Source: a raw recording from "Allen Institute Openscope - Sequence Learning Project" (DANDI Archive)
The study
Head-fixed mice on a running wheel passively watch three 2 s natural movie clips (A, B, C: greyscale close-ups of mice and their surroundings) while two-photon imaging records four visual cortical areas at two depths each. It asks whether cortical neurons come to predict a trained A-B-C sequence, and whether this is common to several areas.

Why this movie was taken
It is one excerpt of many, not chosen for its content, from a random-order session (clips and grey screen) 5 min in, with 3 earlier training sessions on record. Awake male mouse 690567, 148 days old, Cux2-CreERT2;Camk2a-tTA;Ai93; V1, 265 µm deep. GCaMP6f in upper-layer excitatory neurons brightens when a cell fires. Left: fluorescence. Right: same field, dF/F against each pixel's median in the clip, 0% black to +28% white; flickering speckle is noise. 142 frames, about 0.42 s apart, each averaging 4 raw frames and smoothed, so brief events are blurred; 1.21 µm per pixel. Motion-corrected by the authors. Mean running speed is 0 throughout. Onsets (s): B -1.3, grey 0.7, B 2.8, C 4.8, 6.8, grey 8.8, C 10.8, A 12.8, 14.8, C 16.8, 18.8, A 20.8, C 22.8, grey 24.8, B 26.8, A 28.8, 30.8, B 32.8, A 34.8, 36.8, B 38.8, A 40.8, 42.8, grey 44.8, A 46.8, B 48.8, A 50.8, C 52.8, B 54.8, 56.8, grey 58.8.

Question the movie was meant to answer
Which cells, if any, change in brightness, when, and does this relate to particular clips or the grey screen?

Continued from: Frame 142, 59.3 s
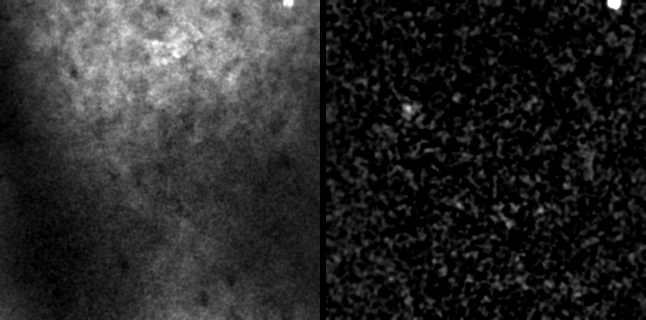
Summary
Layer 2/3 excitatory neurons of V1 combine visual input, arriving largely through layer 4, with recurrent and feedback input. Their firing lets calcium in and brightens GCaMP6f; clearance then dims it, often by more than half in 0.4 s. Here, in a still, awake mouse, about one cell was active per frame until 45 s and about three thereafter, with ten at once in B at 49.6 s. A top neuron fired in the second half of the first three greys (1.7–2.9, 10.1–10.5 and 26.1–26.9 s), but not the fourth. A lower-right neuron fired around the end of five of eleven As. A ring-cluster neuron fired in C at 7.6 s and then in grey at 10.5 s, so it was not a C cell. Late in the last three Bs, upper-left and upper-right edge neurons recurred, and six sites active at 50.5 s were active again at 58.5 s. The tissue kept its outline throughout, so most gains and losses reflect calcium and not a change of depth.

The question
Partly. Scattered single neurons brighten, usually for under a second, during all three clips and grey. Some relation to the stimulus is present: activity patterns were more alike between repeats of the same stimulus than between different ones, more than expected by shuffling the labels, but the effect was small. Nine of 69 active cells preferred one stimulus and moment at p ≤ 0.02, where one or two would be expected by chance. The best candidates are the top neuron (late grey), the lower-right neuron (end of A) and the late-B group of the last three Bs. None is dependable: the top neuron also fired late in B and missed a grey, the lower-right cell missed six As and fired in late B, and the late-B group was absent from earlier Bs. I found no convincing C cell. One excerpt cannot test sequence prediction.

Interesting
1. The top neuron fired about 1.0 to 1.3 s into three of four full greys. This could be a delayed response to clip offset or firing released when the clips stop. Confidence is moderate to low, since it was one of many cells examined. Averaging all greys of the session, compared with shuffled onsets, would test it.

2. The same moment of B recruited overlapping cells at 50.5 and 58.5 s, and partly at 56.4 s, yet none of these late in the Bs before 48 s. Clip drive may reach them only in a more excitable state; at 48.0 s the best-labelled tissue also brightened unusually. I am fairly sure of the overlap, but unsure of its cause. Sorting all Bs by pupil size would help.

3. The diffuse signal followed the clips closely: up in mid-B, briefly up then down in C, down in A. The dimmest regions shared this, with nearly the same time course in a second area recorded from the same mouse in the same session, so stray screen light is the likeliest main cause. Neuropil in mouse V1 can respond more reliably than cells (PMC5519560), and may add to it. Recording with the laser off while the clips play would separate the two.

